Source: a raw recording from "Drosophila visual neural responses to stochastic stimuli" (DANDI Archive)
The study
The authors image neurons of the motion-detection circuit in the optic lobe of living fruit flies by two-photon microscopy during visual stimulation. They alter ion channel expression in single cell types to ask how input timing relates to the speed tuning of the direction-selective T4 (light-edge) and T5 (dark-edge) cells.

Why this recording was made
It is one of many flies, a female labelled T4T5_GC6f_Mi1, by its label a genetic control with the Mi1 driver and no manipulation. T4 and T5 express GCaMP6f, brighter when calcium rises (930 nm excitation). Left: fluorescence, fixed contrast. Right: dF/F against each pixel's 25th percentile in this clip, black -47.5%, white +452.2%, dim pixels damped. The clip covers 0 to 59.69 s in 195 frames, each averaging 4 raw frames (first 780 of 11199), timed at the stated 13 Hz (the series header says 3 Hz, taken to be an error). Stimulus content and times and the scale are not stored; orientation may be rotated or mirrored. Horizontal stripes or uniform flicker are probably stray stimulus light. Frames appear already motion-corrected, so jumps or black margins can occur; one raw frame was moved back. Bleaching is uncorrected.

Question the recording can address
How does calcium signal in T4 and T5 vary over space and time in a control fly during a visual-stimulus session?

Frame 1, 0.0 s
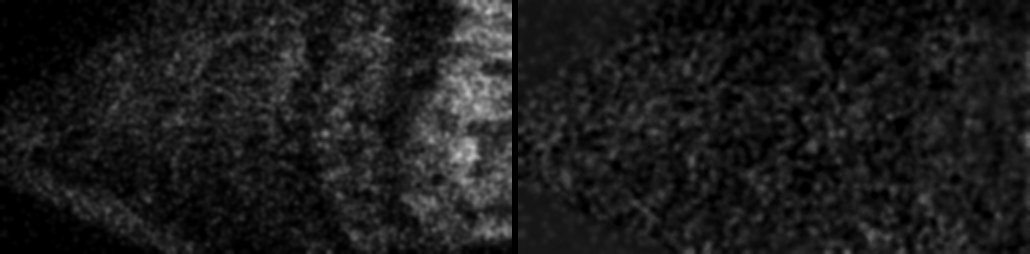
The neurons here are T4 and T5, the first direction-selective cells of the fly's motion pathway. In other work, T4 dendrites in medulla layer 10 compare light-edge inputs arriving with different timing from neighbouring columns, including Mi1, while T5 dendrites in the outer lobula do the same for dark edges. Their axons end in four lobula plate layers, each tuned to one of four cardinal directions, so a moving edge should raise terminal calcium in matching layers and travel across the retinotopic map. The wider study alters ion channels in single cell types to ask how input timing sets speed tuning; this fly, by its label, carries the Mi1 driver without manipulation and supplies the baseline.

The cells are now near resting calcium. GCaMP6f is faint through a broad, tapering neuropil and a neighbouring dim band, and strongest beyond a dark gap, in a region of rounded profiles split by dark clefts. That region is probably the cluster of T4 and T5 cell bodies, which lie in the lobula plate cortex and send their fibres through the lobula plate (PMC6797552). The narrow band, and the neuropil edge facing it, are then probably terminal layers, with fibres to and from the dendrites farther in, though no marker proves this. dF/F shows only scattered, noise-like speckle, with no layer or column responding together.

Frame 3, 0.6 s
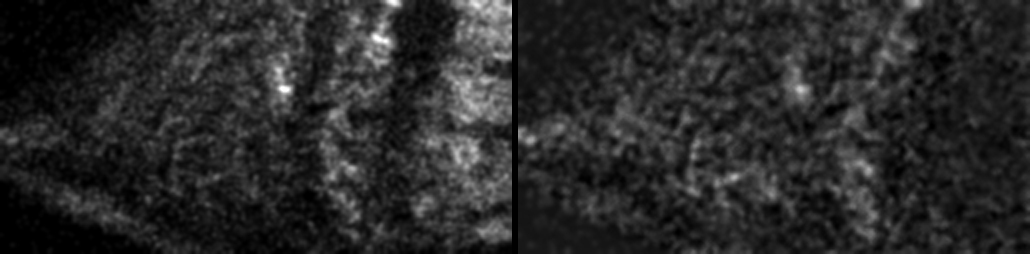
Groups of T4 and T5 processes have left rest and are taking up calcium in patches, in different places at different moments. By 0.3 s GCaMP6f brightens at the tip of the tapering neuropil and along the lower part of the narrow band. By 0.6 s the upper band has brightened, and a compact spot has lit at the neuropil's edge facing the band, while the lower band stays raised but its brightest point has faded.

Calcium rising locally within a few hundred milliseconds fits retinotopic neurons with small receptive fields. The drive is probably the start of the session itself, such as the screen or the scanning laser coming on, because the stray stimulus light stays low and flat from 0.3 s, with no large change in screen brightness to match. Spontaneous activity remains possible. The order along the band hints at spread, but too few moments are sampled to call it a travelling wave.

The strongly labelled region beyond the gap hardly changes in dF/F, as expected if it mainly holds cell bodies, where calcium changes are often small beside the resting indicator.

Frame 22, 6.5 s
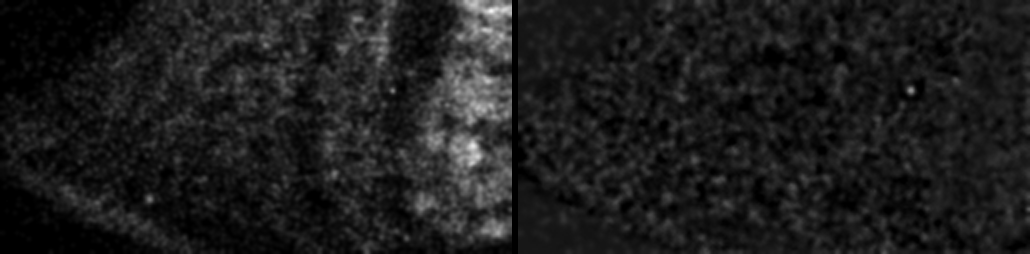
T4 and T5 drift back to rest, so the early calcium rise was a brief episode and not the start of sustained activity. The compact spot at the neuropil edge and the patches along the band have lost their distinct peaks by 1.5 s, but a diffuse elevation remains: the band falls to about half its peak by 2.5 s and reaches baseline only near 7 s. One small response interrupts the decline, a spot at the top of the facing neuropil edge at 4.9 s that is gone by 5.8 s.

Loss of the sharp peaks within about a second suits GCaMP6f unbinding while pumps and exchangers clear calcium from small processes once their input stops. The slower diffuse tail suggests weak drive that wanes over several seconds, such as adaptation to the start of the session. Bleaching explains the fall poorly, because the strongly labelled region beyond the gap keeps its brightness.

The lone bright point beside the gap at 6.5 s is too small and isolated to read as a neural response, and is probably detector noise.

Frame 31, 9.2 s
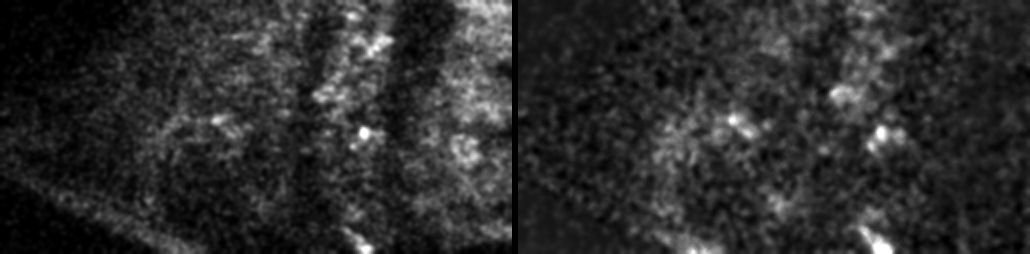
T4 and T5 enter a second calcium episode, stronger and more widespread than the first, after staying at rest through 8.0 s. At 8.3 s the lower end of the narrow band brightens first, with only a weak spot in the tapering neuropil. The band end intensifies by 8.6 s as diffuse elevations appear in the neuropil and upper band. By 8.9 s an arched fibre in the neuropil lights. By 9.2 s, compact hotspots stand out in the middle and upper band, within the neuropil and at its lower edge, the strongest several-fold above baseline.

The stray stimulus light begins to climb at about 9 s, so the screen is probably brightening and light edges are reaching different receptive fields at different times. That input should drive T4, the light-edge cells, with calcium entering terminals in the band and neuropil edge and the fibres that serve them. No single front is visible.

The strongly labelled region rises slightly and keeps its outline, so a focus shift would explain these separate hotspots poorly.

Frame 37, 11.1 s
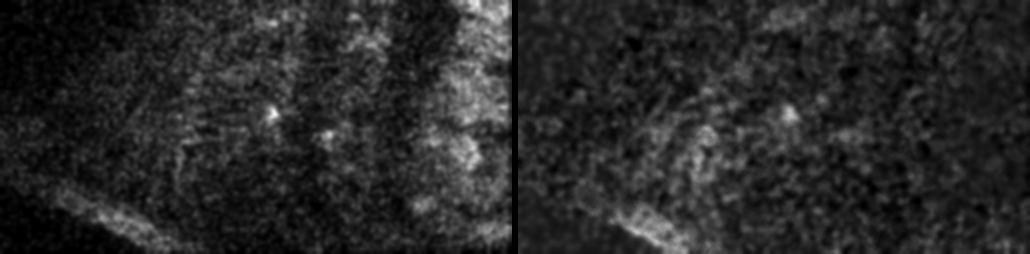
The second calcium episode in T4 and T5 subsides in the narrow band while the tapering neuropil stays active. The band's lower end and middle hotspots persist weakly to 9.8 s, when the hotspot pair above them peaks. By 10.2 s all are weaker, and by 11.1 s the band is near baseline. This staggered fading fits brief local drives ending at different times, with calcium cleared within about a second or two.

The neuropil loses its calcium more slowly. From 9.5 s several parallel, arched fibres brighten in it, and the labelled strip along its lower margin roughly doubles. The fibres stay in place, so they are probably bundled T4 neurites carrying the response rather than smear. A paired spot at the neuropil's top peaks near 10.5 s, and a compact spot appears nearer its middle from 10.8 s.

Stimulus light keeps rising through these seconds, so edges are probably still crossing the screen and have simply left the receptive fields served by this part of the band. The tissue moves too little to explain the changes.

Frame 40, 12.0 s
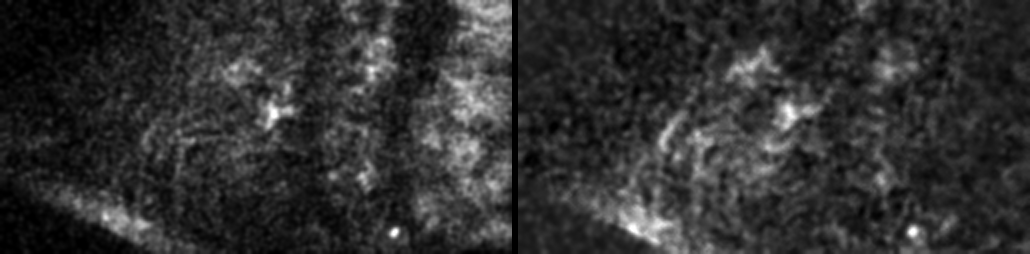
A third calcium episode builds in T4 and T5, first in the tapering neuropil and then in the narrow band. The compact neuropil spot stays in place from 11.1 s, enlarges and by 11.7 s gains a short side branch, so it is probably a local response in a branched process. A second neuropil patch above it strengthens from 11.4 s. In the band, a lower patch appears at 11.7 s and weakens by 12.0 s, as the upper band rises. This staggering again fits separate receptive fields driven at different times, without showing a travelling front.

The strip along the lower tissue margin climbs with them, to about three times its resting brightness by 12.0 s, and the arched fibres and an angular neurite brighten in fixed positions. Stimulus light is still rising, so all of this is probably one continuing response to light edges, reaching different T4 compartments in turn.

The round point at the band's lower end also appears here. The cell-body region holds its place and pattern, so a change of focus is an unlikely cause of these rises.

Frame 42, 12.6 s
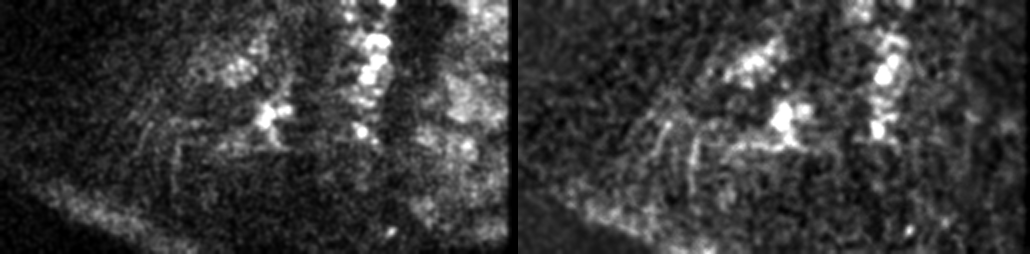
The third calcium episode in T4 and T5 is now clear and strong, with the narrow band recruited from its upper part toward its middle. The upper band, only weakly raised at 12.0 s, breaks into intense beads by 12.3 s. By 12.6 s the chain reaches the middle of the band, while the earlier lower patch has faded. The beads are probably clusters of terminals in neighbouring columns, reached in turn by a moving edge, but two steps cannot establish a travelling wave.

In the tapering neuropil, the compact spot intensifies and joins a thin horizontal process along its lower side, as the patch above also strengthens. This suggests calcium in connected or adjoining terminals.

The whole tissue slides sideways a little at 12.6 s, by much less than the spacing of these structures, so it cannot create the beads. The strip along the lower margin begins to fade as the beads grow, while the strongly labelled region brightens modestly, partly from the stimulus light that is still rising and partly from a few of its rounded profiles. Those are probably cell bodies of the neurons now responding.

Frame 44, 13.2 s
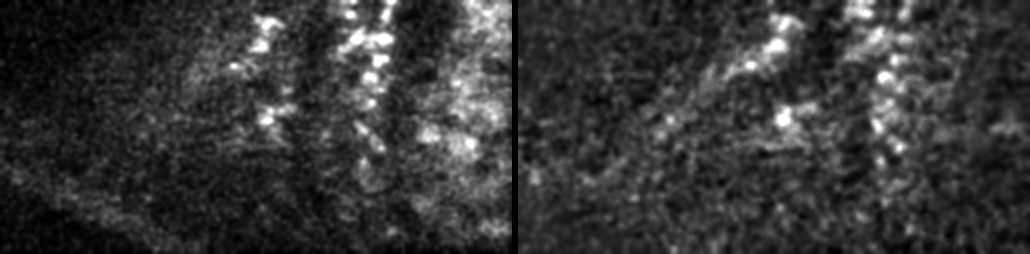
The third calcium episode in T4 and T5 is passing its peak, but the active zone is also shifting. In the narrow band, beads appear below the earlier lowest one at 12.9 s, and a weaker chain reaches farther down by 13.2 s, as dF/F in the upper beads falls. This continues the downward order and strengthens the case for neighbouring columns being driven in turn, though it is still only a few steps.

In the tapering neuropil, the compact spot and its lower process weaken, while the patch above becomes a beaded, slanting streak whose strongest points lie farther up. The spot barely moves, so a rigid shift cannot explain this. The streak probably follows terminals or fibres along one layer, but its layer identity is unknown.

A few rounded profiles in the strongly labelled region now respond too, the clearest doubling its brightness at 12.9 s. They are probably cell bodies of driven neurons, reached by calcium from their own excitation. The arched fibres and the lower margin strip fade as the stimulus light nears its plateau, as expected if the light edges have almost finished crossing.

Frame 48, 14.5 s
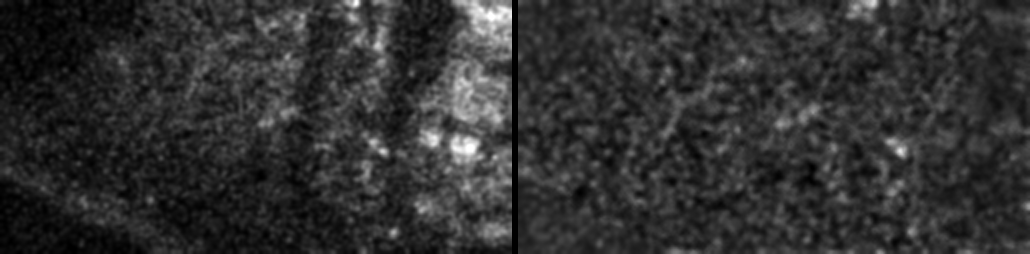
The third calcium episode in T4 and T5 is ending, and the narrow band empties in roughly the order it filled. Its upper beads lose most of their dF/F by 13.8 s, while a patch farther down is still strengthening. By 14.5 s mainly a small lower pair remains. This supports neighbouring columns being driven in turn, although a spot at the band's top edge also persists, so one simple sweep does not explain everything.

In the tapering neuropil, the slanting streak becomes smoother and reaches toward its lower end at 13.8 s, then fades by 14.5 s. The compact spot and its side branch outlast it to 14.2 s and then drop together, as expected if they belong to one terminal or adjoining ones receiving similar drive.

The stimulus light has stopped rising, so the losses probably reflect calcium clearance once no more edges arrive. Responding cell bodies in the strongly labelled region stay raised a little longer, which suits slower clearance from a larger volume and rules out bleaching as the cause of the fall.

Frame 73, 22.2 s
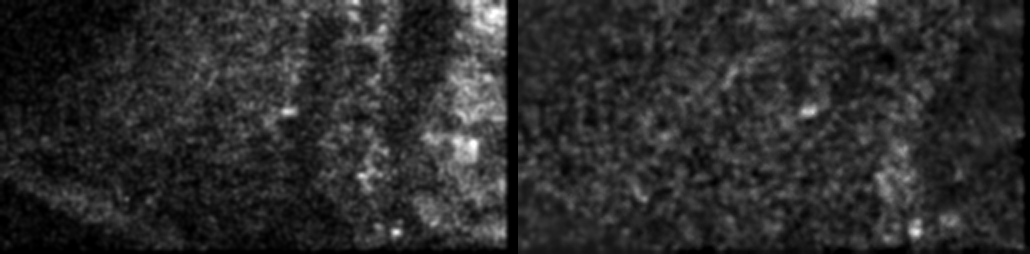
T4 and T5 return to rest after the third calcium episode, then begin a fourth. By 15.7 s the lower pair in the narrow band has lost its peaks, and dF/F stays near speckle through 19.7 s, apart from a uniform lift caused by stray light. At 20.6-20.9 s calcium rises diffusely in the middle of the band and along the lower part of the tapering neuropil's edge. By 22.2 s this gives way to one compact neuropil spot and a patch lower in the band.

The stimulus light explains both halves. It stays high and steady through the quiet seconds, so a bright screen without moving edges leaves these cells near rest. It starts falling at about 21 s, as the new episode begins, so dark edges are probably now crossing and T5, the dark-edge cell, is the likelier source. The change of driver may be why this response is weaker and more diffuse than the last.

A point at the band's lower end and a spot at its top edge brighten along with the rest. Correction margins show that the tissue was shifted, but it is well realigned, so these too are probably responses.

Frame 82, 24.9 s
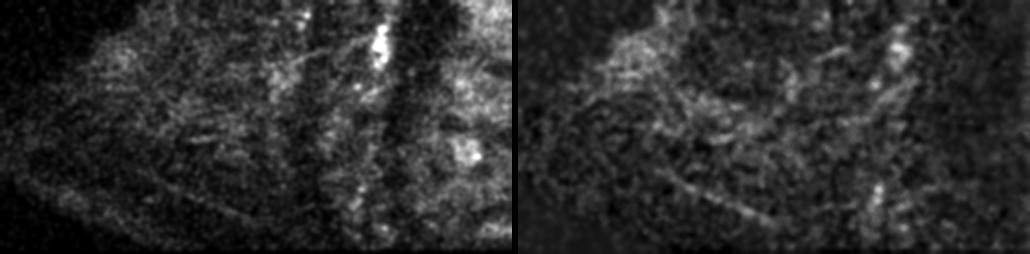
The fourth calcium episode in T4 and T5 does not return to rest before a fifth grows out of it. The compact neuropil spot weakens by 22.8 s and the lower and middle band patches dim by 23.4 s, but calcium stays clearly raised. By 24.6 s the upper band lights strongly, with a smaller response at the facing neuropil edge. Stimulus light falls most steeply now, so further dark edges are probably reaching other receptive fields.

Within the tapering neuropil the active zone climbs, from low near 23.7 s to the middle by 24.6 s and higher by 24.9 s. This ordered shift fits columns driven in sequence.

A straight, thin neurite low in the neuropil brightens from 23.7 s, and the neuropil's upper outer margin nearly triples by 24.9 s. That margin stayed quiet while the light rose, when the lower margin responded instead. The two could be the T5 and T4 dendritic zones, in lobula and medulla, each answering its own edge polarity.

At 24.9 s a thin oblique process spans the dark space between neuropil and upper band. It is probably a fibre linking them.

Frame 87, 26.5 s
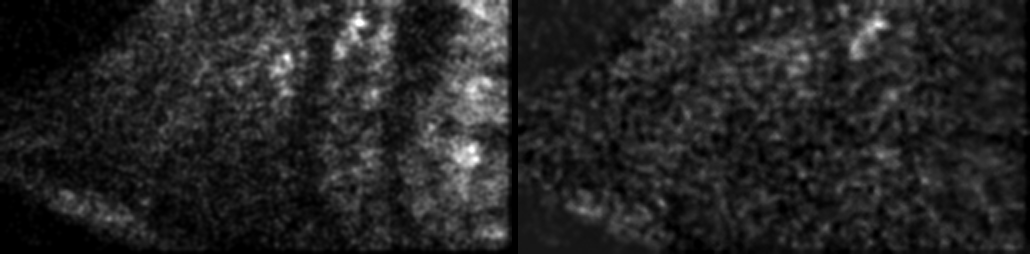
The fifth calcium episode in T4 and T5 is declining, while a different set of processes takes over beside it. In the upper band, the outer strand stays strong and extends downward through 25.5 s, then fades from 26.2 s. A slanting streak on the band's neuropil-facing side rises at 25.8 s, peaks at 26.2 s while the outer strand is still visible, and by 26.5 s is the clearest response. The facing neuropil edge stays active throughout, and its centre of activity continues to climb.

A new set of neurons probably received input as the first drive ended. The two strands may be different terminal layers, in which case cells with different preferred directions would be answering successive edges, though nothing here identifies the layers. Stimulus light reaches its low level at about 26 s, so the last dark edges are probably leaving the field.

The tissue is displaced only slightly, by less than the spacing of the strands, so the handover is probably real. The straight neurite and the oblique process fade in place as the light stops changing, as active fibres would once their input ends.

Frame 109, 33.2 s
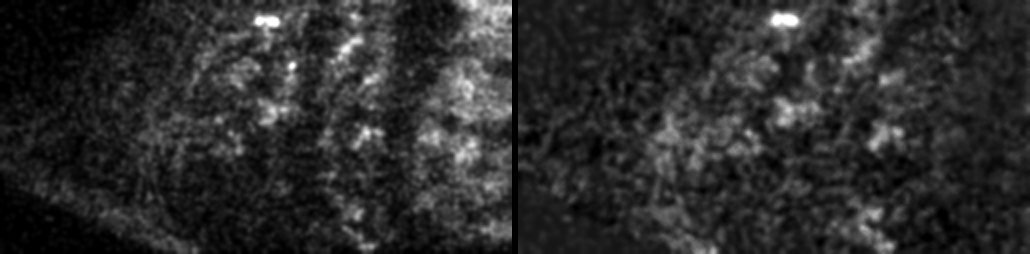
T4 and T5 let the fifth calcium episode run down, rest briefly, then enter a sixth with the most scattered hotspots so far. The slanting streak in the upper narrow band shrinks by 27.7 s and is faint by 28.9 s, while the facing neuropil edge stays active, weakly by the end, to 29.8 s. Stimulus light is already low and steady, so these are probably slow tails of the dark-edge response, in sites holding different cells or receiving separate drives.

dF/F is near speckle at 31.1 s, with a steady dark screen. At 32.0 s small responses return to the upper and lower band, and at 32.3 s a compact cluster lights high on the facing neuropil edge. By 33.2 s patches occupy the band's whole length and much of the tapering neuropil, as stimulus light climbs again. Light edges are probably reaching many receptive fields, so T4 is the likelier source.

The intense paired spot at the neuropil's top is in the place where one lit during the previous rise in light, which favours an active terminal. Arched neuropil fibres also reappear where they were before, in tissue that has barely moved.

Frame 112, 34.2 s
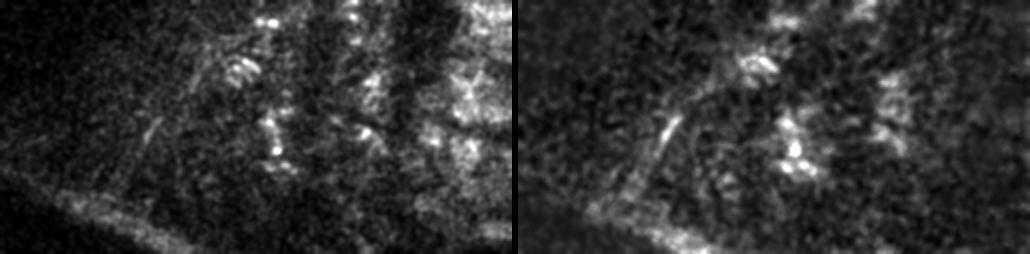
In the sixth calcium episode, T4 and T5 processes along the tapering neuropil's edge facing the band are recruited downward. A two-lobed patch brightens sharply by 33.5 s. Its lower end extends by 33.8 s as the lobe nearer the band fades, and by 34.2 s the strongest points lie below it. The original patch weakens but stays in place, so a rigid shift explains this poorly. A light edge crossing neighbouring receptive fields is the likelier cause, with calcium entering successive terminals. During the earlier fall in light the same edge was recruited upward, so the two edges probably moved differently or drove different subtypes.

The narrow band does not follow the same order: its lower patch fades while the middle strengthens, so the two compartments probably hold cells with different inputs or preferred directions.

The paired top spot persists at 33.5 s, then fades in place, which supports an active terminal. The strip along the lower margin doubles again and a slanting fibre above it brightens, as they did in the previous light rise, consistent with T4 dendrites and their axons. The rounded profile beside the dark gap also responds again, probably a T4 cell body.

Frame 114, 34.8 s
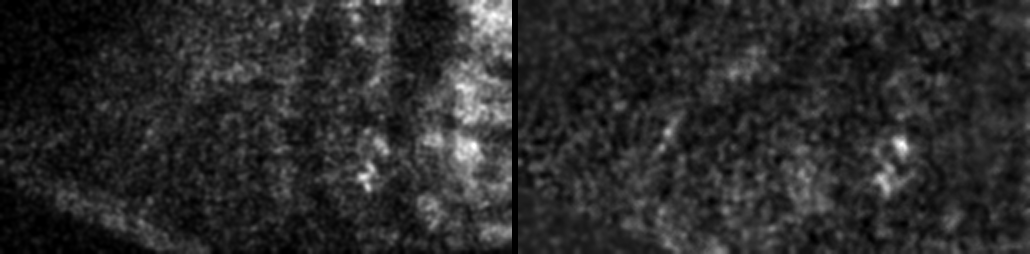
The sixth calcium episode is ending in the tapering neuropil while T4 and T5 processes in the narrow band are recruited farther down. In the band, the upper patch fades by 34.5 s as the one below strengthens, and by 34.8 s the strongest responses are two small clusters, the lower of them clearly beyond the earlier activity. The strongly labelled region moves only slightly, so a sideways shift cannot explain this. A light edge reaching successive columns is the likelier cause.

At the neuropil edge, the top of the chain dims first and its lower end lingers at 34.5 s, leaving only a diffuse elevation by 34.8 s. The band now shows the same downward order, but later, so related receptive fields driven with a delay are possible.

Local calcium clearance fits the neuropil's fast decline. The slanting fibre and the lower margin strip fade with it, although stimulus light is still rising, so the edge has probably moved past the receptive fields served by this plane rather than stopped.

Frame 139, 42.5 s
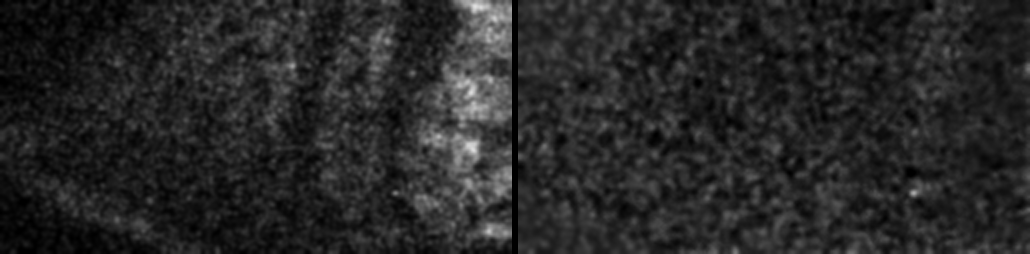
T4 and T5 finish the sixth calcium episode with a last response that keeps moving down the narrow band, then settle into rest. The paired clusters lose their peaks by 36.0 s, leaving a weak elevation along the lower band. From 36.6 s a patch brightens below them, peaks at 37.5 s as a compact spot near the band's lower end, and leaves only a faint trace at 38.8 s. With the clusters before it, this makes a slow, stepwise descent over about three seconds, so an edge crossing successive receptive fields is the likelier cause than a separate drive. Stimulus light reaches its plateau at about 37.5 s, as the descent ends.

The neuropil fibres and tissue margins stay dark meanwhile, so only a small group of columns is still being driven.

From 40.0 s dF/F is mostly speckle on a uniform lift from stray light. The upper band still shows fluorescent strands without a matching dF/F rise, which suggests resting indicator in dense processes rather than activity. A bright but unchanging screen again leaves the cells quiet. The lone point at 42.5 s is probably noise.

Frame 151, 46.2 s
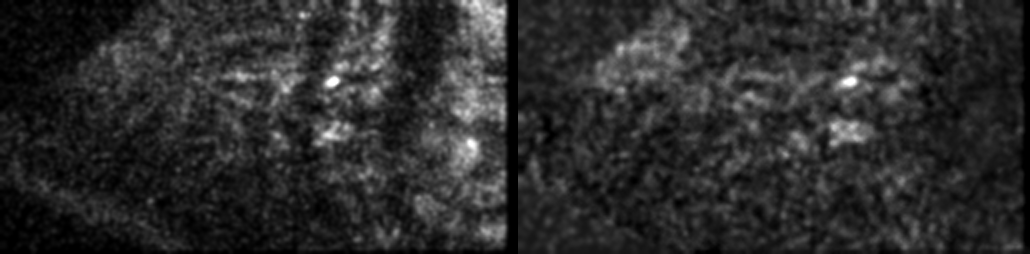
T4 and T5 stay at rest for about two more seconds, then begin a seventh calcium episode. dF/F is near speckle through 44.6 s, apart from a faint point at the top of the narrow band at 43.7 s that does not last. Stimulus light begins to fall at about 44.9 s, and at 45.5 s the upper band rises weakly. By 46.2 s an intense compact spot stands on the band's neuropil-facing side, with a broader patch below it and weaker ones along the facing neuropil edge. Dark edges are probably crossing the screen again, raising calcium in small groups of T5 processes.

The upper outer margin of the neuropil also brightens sharply, as it did during the previous fall in light and not while light rose. This supports reading it as a dark-edge compartment, probably T5 dendrites in the lobula.

A correction margin widens, but the realigned tissue is nearly still, so the compact spot is probably an active process. The strongly labelled region shows no matching rise, so a general brightness change is unlikely. One sampled moment cannot show a direction of spread.

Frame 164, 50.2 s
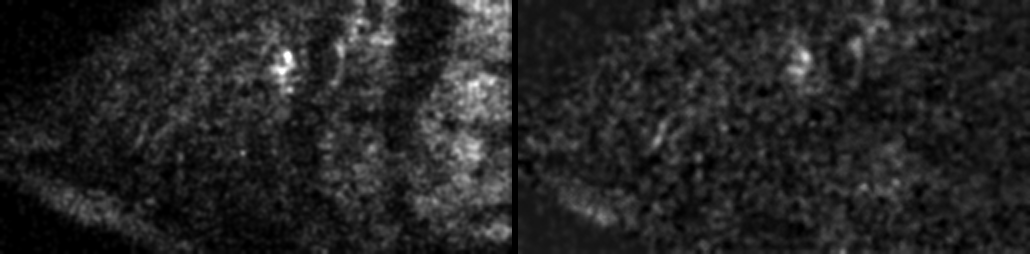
The seventh calcium episode in T4 and T5 moves down the narrow band, flares once more near its lower end, and then a new response starts near the top. The compact spot stays in place but dims by 46.8 s, while the patch below it gives way to smaller responses farther down. By 47.4-48.0 s mainly a patch near the lower end remains. This downward order probably reflects a dark edge crossing successive receptive fields. The lower patch weakens by 48.6 s and then brightens again, most at 49.5 s, so it was driven twice.

From 49.8 s a two-lobed spot brightens at the neuropil edge, strong by 50.2 s, when a thin process also lights in the upper band. The same upper sites took over late in the previous fall in light, so this is probably a repeat of that response. Stimulus light reaches its low level at about 49.5 s.

An angular neurite brightens at 46.8-47.7 s and the straight neurite low in the neuropil at about 47.7-49.5 s. Both lie exactly where they did before, so they are probably fibres active in turn, not new structures coming into focus.

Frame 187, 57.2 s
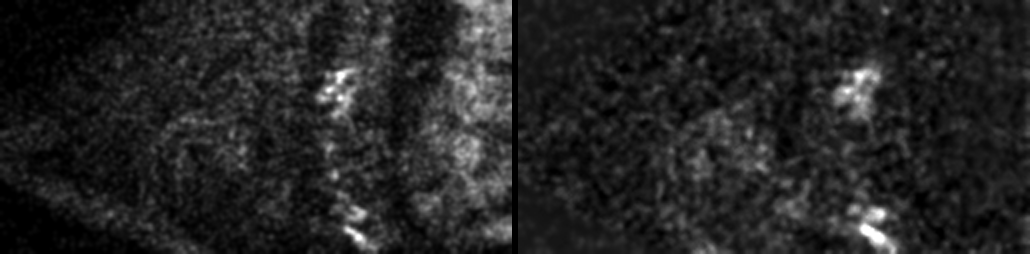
T4 and T5 finish the response that began near the top, rest, then enter another strong calcium episode. The neuropil-edge spot peaks at 50.5 s and weakens by 51.4 s, while the upper band holds several small patches. They outlast the fall in stimulus light by a second or two, as after the previous fall. dF/F is near speckle from 53.5 to 56.0 s, under a steady dark screen.

At 56.6 s the lower end of the band lights first, and by 57.2 s a beaded cluster is intense in the upper-middle band as well, with weak beads between. One edge moving down cannot give this order, so separate receptive fields were probably driven within about half a second. The band end also led the first rise in light near 8.3 s, and an arched fibre brightens with it again, so the same T4 processes are probably answering a repeated light edge.

Active periods after rest have now begun near 8, 20, 32, 45 and 57 s. This roughly 12 s rhythm follows the stimulus light, which rises and falls in turn, so the activity is visually driven rather than spontaneous.

